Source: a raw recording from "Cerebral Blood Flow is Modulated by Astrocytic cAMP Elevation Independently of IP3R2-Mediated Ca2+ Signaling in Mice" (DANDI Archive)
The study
The authors ask whether a rise in cAMP in astrocytes, the cells that wrap the brain's blood vessels, changes vessel diameter, and whether this needs calcium release through IP3R2. bPAC, a bacterial enzyme that makes cAMP under blue light, was expressed in mouse cortical astrocytes by AAV.

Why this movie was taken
It is one of many recordings in bPAC and control mice given a 25 ms blue-light pulse; it was not chosen for what it shows and may be uneventful. A 10-week-old male bPAC mouse under ketamine-xylazine; somatosensory cortex from above, one-photon macroscope. A red astrocytic calcium indicator brightens as calcium rises; vessels are dark, single cells unresolved. Left: fluorescence. Right: smoothed change from the first 14 s (mid-grey none, white brighter, black dimmer; ±35.9%). The clip is an excerpt, 0 to 89.4 s, 150 frames about 0.6 s apart, each averaging three raw frames. The pulse is expected at about 14 s, from the study's other recordings; it is not stored or clearly visible here. Blood volume, movement and bleaching also alter brightness; motion and bleaching are uncorrected. Scale not recorded; the view may be rotated or mirrored.

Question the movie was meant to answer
Does the astrocytic calcium signal change after the blue-light pulse in a bPAC mouse, and if so in which direction, when and where?

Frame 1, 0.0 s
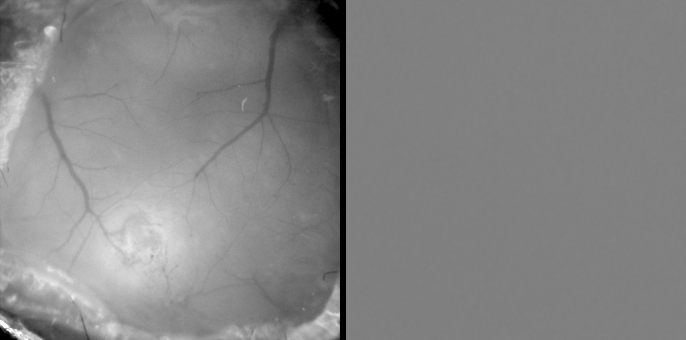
Astrocytes tile this patch of somatosensory cortex and wrap its vessels with their endfeet, which places them between neurons and blood flow. Pial vessels branch across the surface and appear dark because haemoglobin absorbs light; these images alone do not securely separate arteries from veins. The astrocytes carry a calcium indicator, so brightness reports their pooled cytosolic calcium, scaled by how much indicator each region expresses. The glow around a small, irregular area near the tip of one vessel tree is probably where AAV delivery gave the strongest expression, although resting calcium, scattered light or altered tissue at an injection site could add to it.

In astrocytes elsewhere, calcium rises largely when Gq-coupled receptors generate IP3 and open IP3R2 on the endoplasmic reticulum. Here blue light should instead make bPAC convert ATP to cAMP, which acts through PKA and Epac. The experiment asks whether that second messenger alone feeds into calcium release, and whether vessels respond.

For now the astrocytes are at rest under ketamine-xylazine, which in other work dampens their spontaneous calcium activity. The change map is uniformly near zero, including around the bright area, so no region departs from its baseline before the expected pulse.

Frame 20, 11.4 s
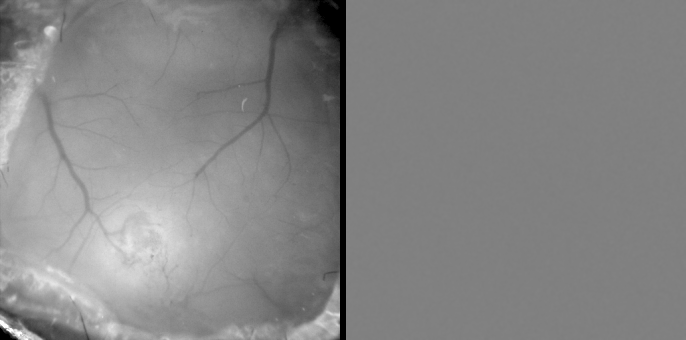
The astrocytes stay at rest through these 11 s: their pooled calcium signal holds at baseline everywhere, including the strongly fluorescent patch and the tissue along both vessel trees, and the pial vessels keep their visible outlines. No wave or regional rise crosses the cortex, which fits the low spontaneous activity expected under ketamine-xylazine. Brief events in single cells or endfeet could still be occurring, since they would be averaged away here.

The steadiness also suggests that the imaging light is not driving bPAC strongly enough to move calcium, although cAMP itself is not measured and some dark or light-leak activity remains possible. Bleaching and slow blood-volume drift are likewise too small to see so far. Because these frames belong to the period that defines the baseline, the map is bound to average near zero; the informative part is that nothing fluctuates within it. A later sustained departure would therefore stand out against a quiet network.

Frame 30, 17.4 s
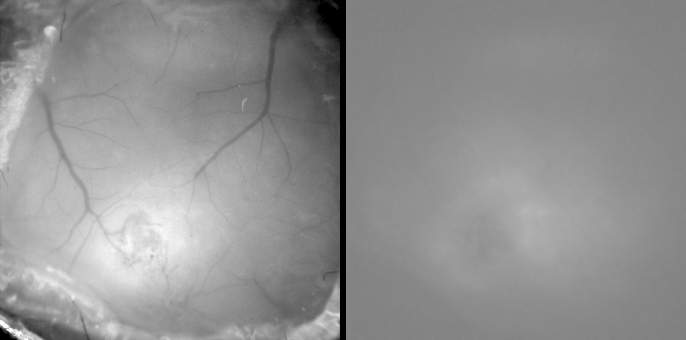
The astrocytes have begun to raise their calcium: the indicator stays at baseline through 15.6 s, is up about 2% at 16.2 s in the most responsive tissue, then climbs to roughly a seventh above baseline there by 17.4 s. If the pulse came at about 14 s, the lag of around 2 s fits an enzymatic relay, with bPAC building up cAMP and its effectors then promoting calcium entry or release. A direct flash artefact is unlikely, also because two control mice given the same pulse show no rise at this time. Whether IP3R2 supplies the calcium cannot be read from this movie.

The rise is broad and strongest in tissue around the bright patch, especially on the side facing the other vessel tree, while the patch's core gains less than half as much. That weakens the idea that its glow reflects only high expression; altered tissue, high resting calcium or a nearly saturated indicator could blunt its response. Reduced blood volume could also brighten the signal, but the change does not trace the pial vessels, whose outlines show no obvious change.

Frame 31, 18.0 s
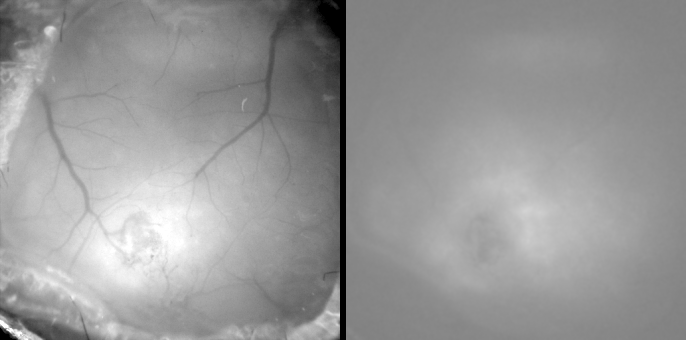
The astrocytes' calcium rise is close to full speed. In 0.6 s the strongest area, beside the bright patch, climbs from roughly a seventh to a fifth above baseline, only slightly more than it gained in the preceding 0.6 s. The acceleration of the first second is therefore easing there, while the wider cortex is still speeding up. More cells are probably being recruited while each one's calcium keeps climbing. Calcium-induced release could have steepened the onset, but pooled fluorescence cannot show it.

The pattern intensifies largely in place, with no wavefront leaving the hotspot, and weaker, more distant tissue rises too. This favours many astrocytes responding together to a shared trigger, as a light pulse would provide, over a wave passed from cell to cell. The patch's core gains about half as much as the strongest tissue, so it responds weakly.

Faint darker lines now follow parts of the vessel trees, where the signal gains less than in neighbouring tissue. The trunks' measured widths stay within about 2% of baseline and the tissue is not moving, so a smaller astrocytic signal over the blood explains the lines better than dilation.

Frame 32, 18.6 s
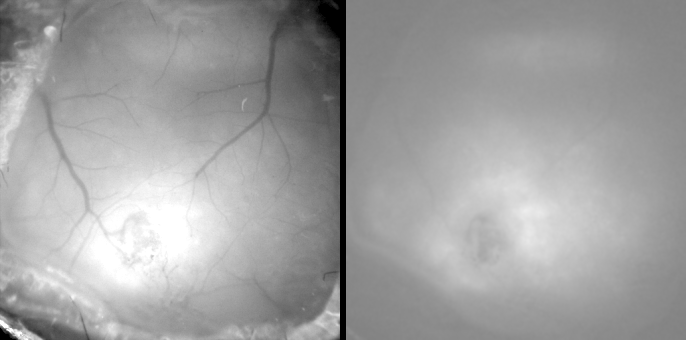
The astrocytes keep loading calcium at about the pace of the previous step: the strongest tissue, beside the bright patch, goes from roughly a fifth to nearly three tenths above baseline. The steep phase therefore continues with no plateau, so calcium entry or release still outpaces pumping into stores and out of the cell. Sustained cAMP signalling could do this, since cAMP and its effectors should outlast a 25 ms pulse.

A band of distant cortex near the upper vessel branches is also brightening, slightly more than the tissue between it and the main area. Another bPAC mouse shows a similar shelf at nearly the same distance from the edge of the field, so the band is probably shaped by illumination or the window more than by a second group of responsive astrocytes. The band and the gap rise together, so the gap is not a silent barrier; distant astrocytes probably respond too, but light scattered from the hotspot may contribute.

The patch's core gains less than 5%, and its weak response matches the irregular dark tissue there. This makes altered tissue with fewer responsive astrocytes more likely, though indicator saturation remains possible. Pial vessels show no clear diameter change.

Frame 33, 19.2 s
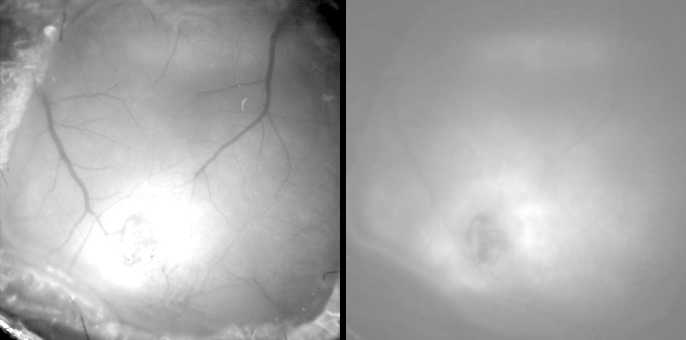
The astrocytes' calcium is still climbing, but the rise is starting to slow: the strongest tissue beside the bright patch goes from nearly three tenths to roughly a third above baseline, a smaller step than the last. The wider cortex and the patch's core also gain less than in the previous step, so the slowing is not only clipping, though the hotspot is reaching the top of the map's range. Calcium removal is probably catching up with entry or release, or release is itself beginning to flag.

The patch's core gains about 4%, to just under a fifth above baseline, still only about half the level of the strongest tissue. Its indicator is not fully saturated, and responsive astrocytes probably lie in or beneath it, although scattered light from neighbours could contribute.

The vessel trees stand out more sharply as lines of smaller gain. Non-astrocytic signal and absorbing blood over the vessels would do this as the tissue around them brightens; the trunks' widths show no clear change.

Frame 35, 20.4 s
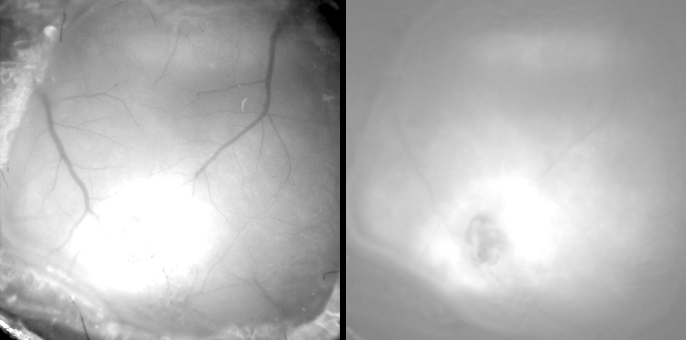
The astrocytes' calcium is still rising, more slowly, and now with a second strong focus across the patch's core from the first. The main hotspot has passed the map's ceiling of about 36%, so its own peak and slowing can no longer be read. Its clipped area widens over 1.2 s, but the surrounding tissue and distant cortex brighten at the same time. The spreading edge is therefore probably cells crossing the ceiling in order of response strength, with no need for a travelling wave.

The core also climbs, from just under a fifth to about a quarter above baseline, yet its darkest marks still gain least. That suggests sparse responsive astrocytes or absorbing tissue there more than indicator saturation. Some of the weak, widespread gain may be light scattered from the hotspot.

The vessel tip entering the patch vanishes into the glare, which is not evidence of constriction; the larger pial vessels show no clear diameter change.

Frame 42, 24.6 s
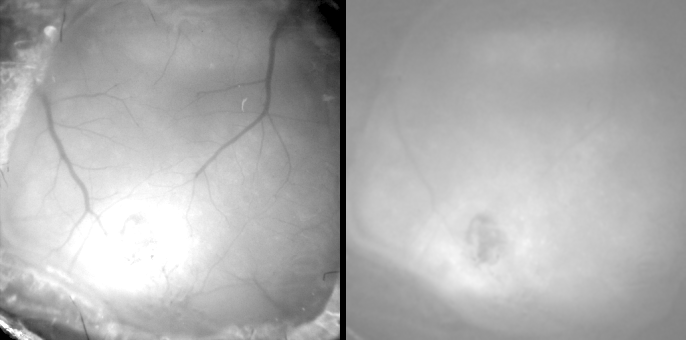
The astrocytes' calcium passes its peak and begins to recover. The response is broadest at about 21.0 to 21.6 s, is shrinking by 22.8 s, and by 24.6 s the main hotspot is back below the map's ceiling, at very roughly a quarter above baseline. Removal now exceeds entry or release, probably because pumps are refilling stores and extruding calcium as release channels inactivate or stores run down. cAMP may also be falling, but it is not measured.

The focus across the core peaks slightly later and stays the stronger of the two. The main hotspot falls faster than its surroundings, so a broad, flatter elevation remains, and the distant band fades too. This suggests local differences in release or clearance, with no front travelling away.

Bleaching alone would not give this rise and reversal. Increased blood volume could add to the dimming, but the larger vessels show no clear widening, and the vessel tip reappears simply because the glare recedes.

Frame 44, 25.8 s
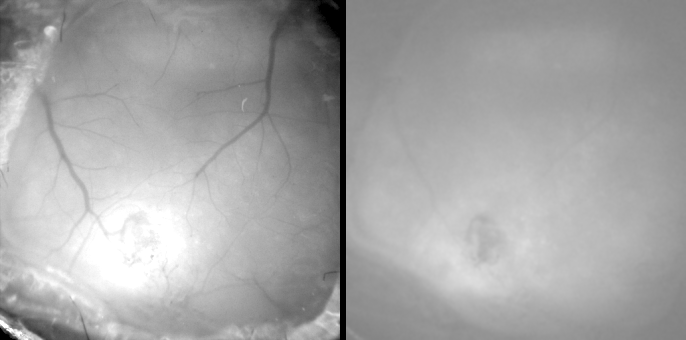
The astrocytes keep clearing calcium, quickly and nearly everywhere at once. Over 1.2 s the stronger focus across the patch's core falls from roughly three tenths to about a quarter above baseline, and the main hotspot, surrounding tissue and distant band fade with it. The fall is steady but slower than the steep rise, as expected if pumps work against some continuing release or entry, or if the indicator itself releases calcium slowly. Both foci fade in place, so the recovery, like the onset, shows no travelling front.

The core changes least, probably because it gained least; its dark marks therefore contrast less with their surroundings.

The lines along the pial vessels also weaken as the calcium signal falls. This fits smaller astrocytic gain over vessels better than sustained dilation, and their raw outlines show no clear widening. Rising blood volume in unresolved capillaries could still deepen the dimming. Calcium remains above baseline, so recovery is incomplete.

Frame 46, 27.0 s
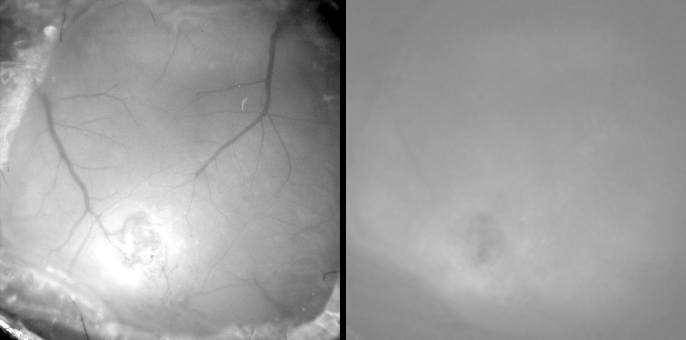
The astrocytes go on clearing calcium at much the same pace: the stronger focus across the patch's core falls from roughly a quarter to about a fifth above baseline in 1.2 s. The surrounding tissue fades with it, and the distant band is barely distinct from its neighbours. No region shows a second rise, and the foci keep their places.

In other work, bPAC remains active for seconds to tens of seconds after a brief flash. Calcium may therefore be falling while some cAMP is still being made, which would point to store depletion, channel inactivation or stronger pumping. Phosphodiesterases could also be lowering cAMP; this movie cannot separate these.

The dark lines along the vessel trees have almost gone from the change map, the right-hand tree's first, while the vessels themselves keep their outlines. Their fading with the astrocytic signal again favours unequal calcium gain over lasting dilation. Recovery remains incomplete.

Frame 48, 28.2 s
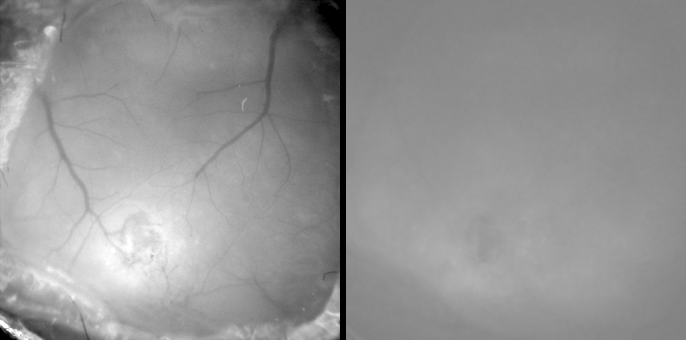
The astrocytes are still clearing calcium without a pause: over 1.2 s the tissue bordering the patch's core falls from roughly a fifth to between a tenth and a seventh above baseline. Cortex farther away is now only a few percent up, and the distant band has merged into its neighbours, so the remaining elevation is centred on the tissue that responded most. Weak and strong areas fade together, probably because they share similar clearance and differ mainly in how much calcium they gained.

The fall has not obviously slowed as baseline approaches. Simple pump-driven decay should taper, so continued loss of release or entry may be helping, or a slow rise in blood volume may be adding dimming; pooled fluorescence cannot separate these.

The core's dark marks are fainter because their surroundings have dropped toward them. The last vessel lines have essentially left the change map, while the pial vessels keep their outlines, so there is still no evidence of lasting dilation.

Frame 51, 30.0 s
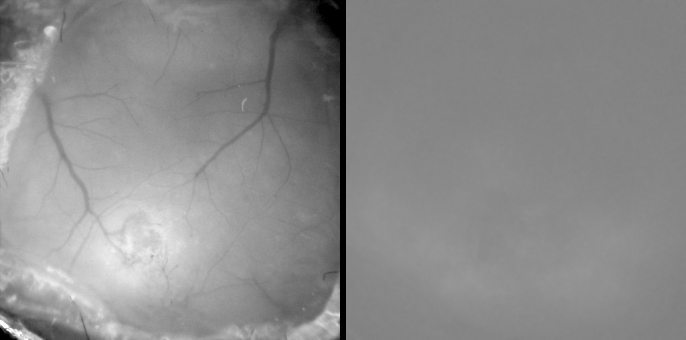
The astrocytes have now nearly returned to resting calcium, about 14 s after the rise began. Over 1.8 s the strongest remaining elevation falls from between a tenth and a seventh to roughly a twentieth above baseline, while distant cortex sits only a percent or two up. The fall continues without a second rise. It may be easing slightly, as expected when pumps have less calcium left to remove, so the lack of tapering I noted at 28.2 s now counts less as evidence for an added process.

What remains is a shallow band around the patch's core, mostly on the side away from the vessel trees. The core's dark marks have almost left the change map as their surroundings drop toward them, although the marks persist in the tissue itself. That fits a fixed local difference in responsiveness. The response so far is thus a transient; whether cAMP has also fallen is unknown. The pial vessels show no clear widening or narrowing.

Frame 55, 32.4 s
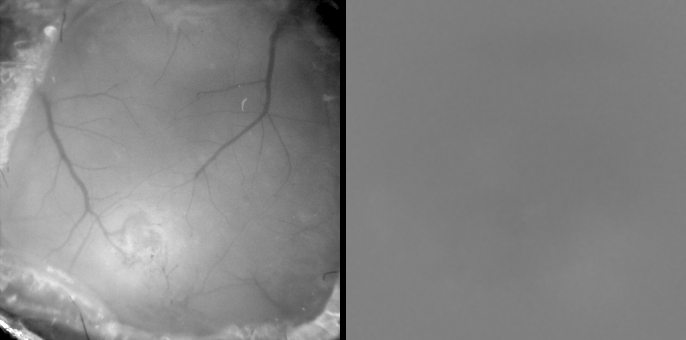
The astrocytes have cleared their extra calcium, about 16 s after the rise began, and much of the cortex already reads slightly below rest. Over 2.4 s the strongest remaining elevation falls from roughly a twentieth to only a percent or two above baseline. That is clearly slower than before, so the fall is tapering, as pumps running short of excess calcium would produce. Yet the signal is not simply settling at rest.

The shallow band around the core has broken up. Its last trace lies to one side, beyond the tip of the right-hand vessel tree, while the core is about 1% low and the tissue between the trees 1 to 2% low. Distant cortex, which gained least, is about 2% below. Calcium could be undershooting rest because pumps remain stimulated or stores are refilling. A modest rise in blood volume would dim the signal too, and bleaching probably adds less than a percent, judging from control mice at this time. The pial vessels keep their outlines, with no clear widening to support a large-vessel contribution.

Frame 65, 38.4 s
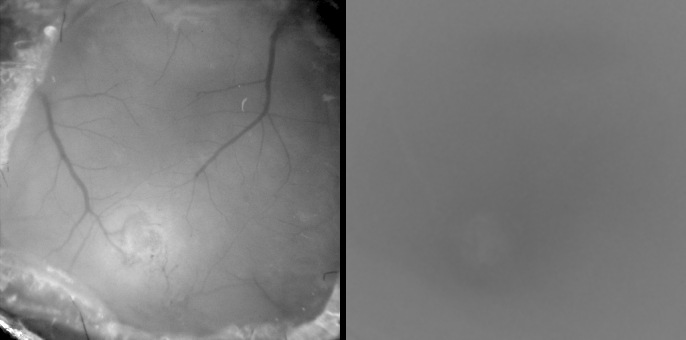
The astrocytes' signal sinks further below rest, so the dip is real. Over 6 s the tissue around the patch's core and toward the other vessel tree falls from 1 to 2% to roughly 6% below baseline, slowly and without a moving front.

The dip roughly mirrors the earlier rise: deepest in the strongly responding tissue and shallower in the core and distant cortex, at about 4%. Bleaching explains only part of it: control mice given the same pulse also dim most near the middle of the field, but by only about 1% at this time. The excess is therefore probably linked to the preceding bPAC response. Cytosolic calcium may be undershooting because pumps remain stimulated or stores are refilling, but increased local capillary blood volume could match it too.

Part of the left-hand vessel trunk now appears faintly lighter than its neighbours in the change map, having dimmed less. This fits weaker astrocytic signal over vessels; the trunk's width is within about 1% of baseline and the tissue is not moving.

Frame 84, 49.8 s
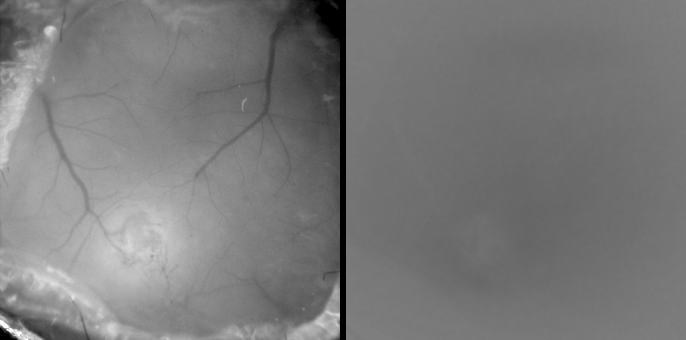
The astrocytes' signal settles into a sustained state below rest. The dip deepens by about a percent until about 47 s, to roughly 7% below baseline between the patch's core and the other vessel tree, then holds with no clear recovery or second calcium rise up to 49.8 s. From about 25 s onward the fall and the dip follow one smooth decay with a time constant of about 4 s, as if the signal were relaxing to a new, lower level.

A plateau suggests that a new balance has been reached. Pumps or store refilling may be holding cytosolic calcium low, possibly under lingering cAMP, but purely passive refilling would probably fade as stores fill. Increased capillary blood volume, outlasting the calcium transient, could also keep the tissue dim. Bleaching adds a shallow, widespread loss, little more than 1% by this time in control mice, so it cannot account for most of the dip.

The regional pattern stays in place, with the core remaining about 2% less depressed than its surroundings. The larger pial vessels show no clear widening, so a vascular contribution, if present, would lie mainly in vessels not resolved here.

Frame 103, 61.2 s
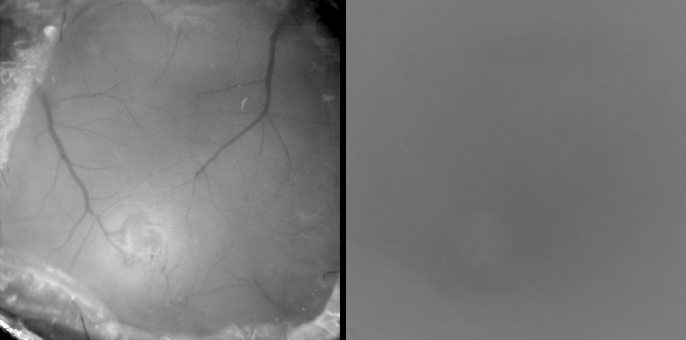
The astrocytes' signal stays in its low state: the tissue between the patch's core and the other vessel tree remains roughly 7% below baseline through 61.2 s, with no clear recovery and no second calcium rise. The dip has now lasted longer than the calcium transient itself. This makes a brief overshoot by the pumps, or simple store refilling, less likely as the whole explanation. A lasting shift in calcium balance, perhaps under lingering cAMP, or raised capillary blood volume would fit better.

The regional pattern is softening slightly: the contrast between the core and its surroundings, and that of the faint distant band, has shrunk by a tenth or two of a percent since about 48 s. Control mice meanwhile dim by about half a percent more, while the level here holds or even lifts slightly. A slowly fading undershoot, or blood volume easing back, over a slow widespread bleaching loss would produce this balance. The left-hand vessel trunk still dims a little less than the tissue beside it, and its width has not increased.

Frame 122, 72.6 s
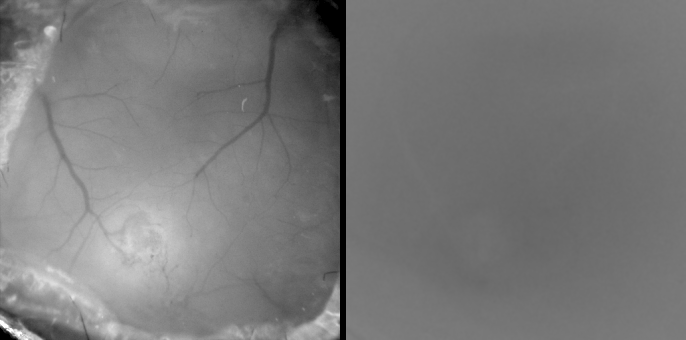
The astrocytes remain in their low state, with no clear change in level. The tissue between the patch's core and the other vessel tree stays roughly 7% below baseline through 72.6 s, nearly a minute after the expected pulse, and no second calcium rise or spontaneous event interrupts it. Stores may have refilled by now without triggering another release, or may still be too depleted to support one; this movie cannot tell which.

The core stands out a little less from its surroundings than at 61.2 s, by about a tenth of a percent, which continues the slow softening. A fading undershoot or a slow reversal of capillary blood volume, offset by widespread bleaching, could do this.

The pale line along the left-hand vessel trunk is faint, about 0.3%, but steady, and the tissue does not shift beneath it. It probably reflects weaker astrocytic signal over the blood, so it says little about diameter by itself. The trunk's measured width shows no dilation.

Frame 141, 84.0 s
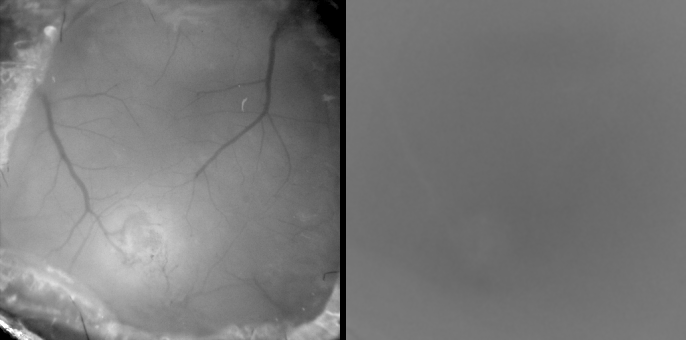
The astrocytes hold their low state, with no second calcium rise and no recovery through 84.0 s, about 70 s after the expected pulse. The tissue between the patch's core and the other vessel tree is roughly 7% below baseline. A small further dimming, of less than half a percent since 72.6 s, is shared by the most responsive tissue, the core and the cortex around the right-hand tree.

Because this late drift is widespread and does not follow the map of the calcium response, slow bleaching, which also dims control mice, or a general increase in blood volume explains it better than a deepening calcium undershoot. It does not account for the dip as a whole, which remains more than twice as deep as the loss in those controls. The core still dims about 2% less than its surroundings, so a regional component remains. The pial vessels keep their outlines, with no clear widening.

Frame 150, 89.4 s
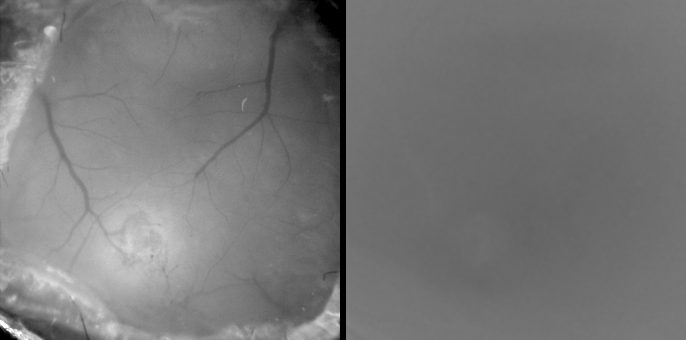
The astrocytes end the recording in the same low state. Tissue between the patch's core and the other vessel tree is roughly 7 to 7.5% below baseline, about 75 s after the expected pulse, with no second calcium rise and no recovery. The slight widespread dimming continues, by a few tenths of a percent since 84.0 s and in strongly and weakly responding cortex alike, as slow bleaching or blood-volume drift would produce. The core still dims about 2% less than its surroundings.

This animal's astrocytes therefore show one strong, transient calcium rise, starting about 2 s after the expected pulse, peaking within a further 5 to 6 s and gone by about 32 s. Two control mice given the same pulse show no such rise, only a slow loss of 2 to 3%, while other bPAC recordings show the same rise and dip; this supports bPAC-made cAMP as the trigger. The later dip exceeds the control loss, so bleaching is only part of it; low calcium and added capillary blood remain open. Testing IP3R2 needs animals lacking it. The larger pial vessels show no dilation, their widths staying within about 2%.

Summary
Astrocytes link neurons to blood vessels through their endfeet; here blue light should make bPAC produce cAMP in them, and a calcium indicator reports their pooled response. The astrocytes stayed quiet until 15.6 s. Calcium then rose from about 16.2 s, steeply from 16.8 to 18.6 s, slowed, and exceeded the map's ceiling of about 36% by 20.4 s beside the brightly fluorescent patch. The response was broadest at 21.0 to 21.6 s. Most of the cortex reached half of its own peak within about a second, with no travelling front, so a shared trigger is likelier than a cell-to-cell wave.

Pumps then outpaced calcium entry or release: the signal was falling by 22.8 to 24.6 s and near baseline by 30 to 32.4 s. It sank to about 6% below rest by 38.4 s and stayed roughly 7% low in the most affected tissue until 89.4 s. Control mice lost only 2 to 3% by then, so bleaching explains part of the dip; lasting low calcium and added capillary blood could explain the rest. The larger pial vessels did not dilate, their widths staying within about 2%.

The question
Yes: the astrocytic calcium signal increases transiently, starting about 2 s after the expected pulse. It is strongest around the bright patch, weaker in distant cortex, and near baseline by about 32 s. The frames at 0.0 to 15.6 s show the quiet baseline, 16.2 to 20.4 s the rise, and 24.6 to 32.4 s the recovery. A decrease of several percent follows by 38.4 s, but it may not be calcium.

The movie answers direction, place and timing clearly for this animal, except that clipping hides the peak size. It answers cause only partly, since the pulse is not recorded. Two control mice given the same pulse show no rise, and other bPAC recordings show a similar one, which supports bPAC as the cause. The movie cannot test IP3R2.

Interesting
1. The signal stays below rest for about 50 s, deepest in tissue that had responded strongly, and other bPAC recordings dip too. Astrocytes may have reset their calcium balance, or capillaries may hold more blood. I am confident that the dip exceeds the slow loss in controls, but not of its cause. Imaging a calcium-insensitive fluorophore with haemoglobin reflectance would separate these.

2. The patch's core, with its dark marks, rises less and later dims less than its surroundings. Injection damage or reactive astrocytes could blunt signalling, although absorption or background fluorescence could too. The difference is clear; the explanation is a guess. Histology for GFAP, indicator and bPAC, plus two-photon imaging, would test it.

3. A distant band brightens slightly more than the cortex between it and the main area. A similar shelf lies at nearly the same place in the field in another bPAC mouse, so illumination or the window probably shapes it more than a second group of responsive astrocytes. I am confident in the band and fairly confident that it is not separate biology. Rotating the animal under the microscope, or mapping illumination with a uniform fluorescent slide, would settle it.

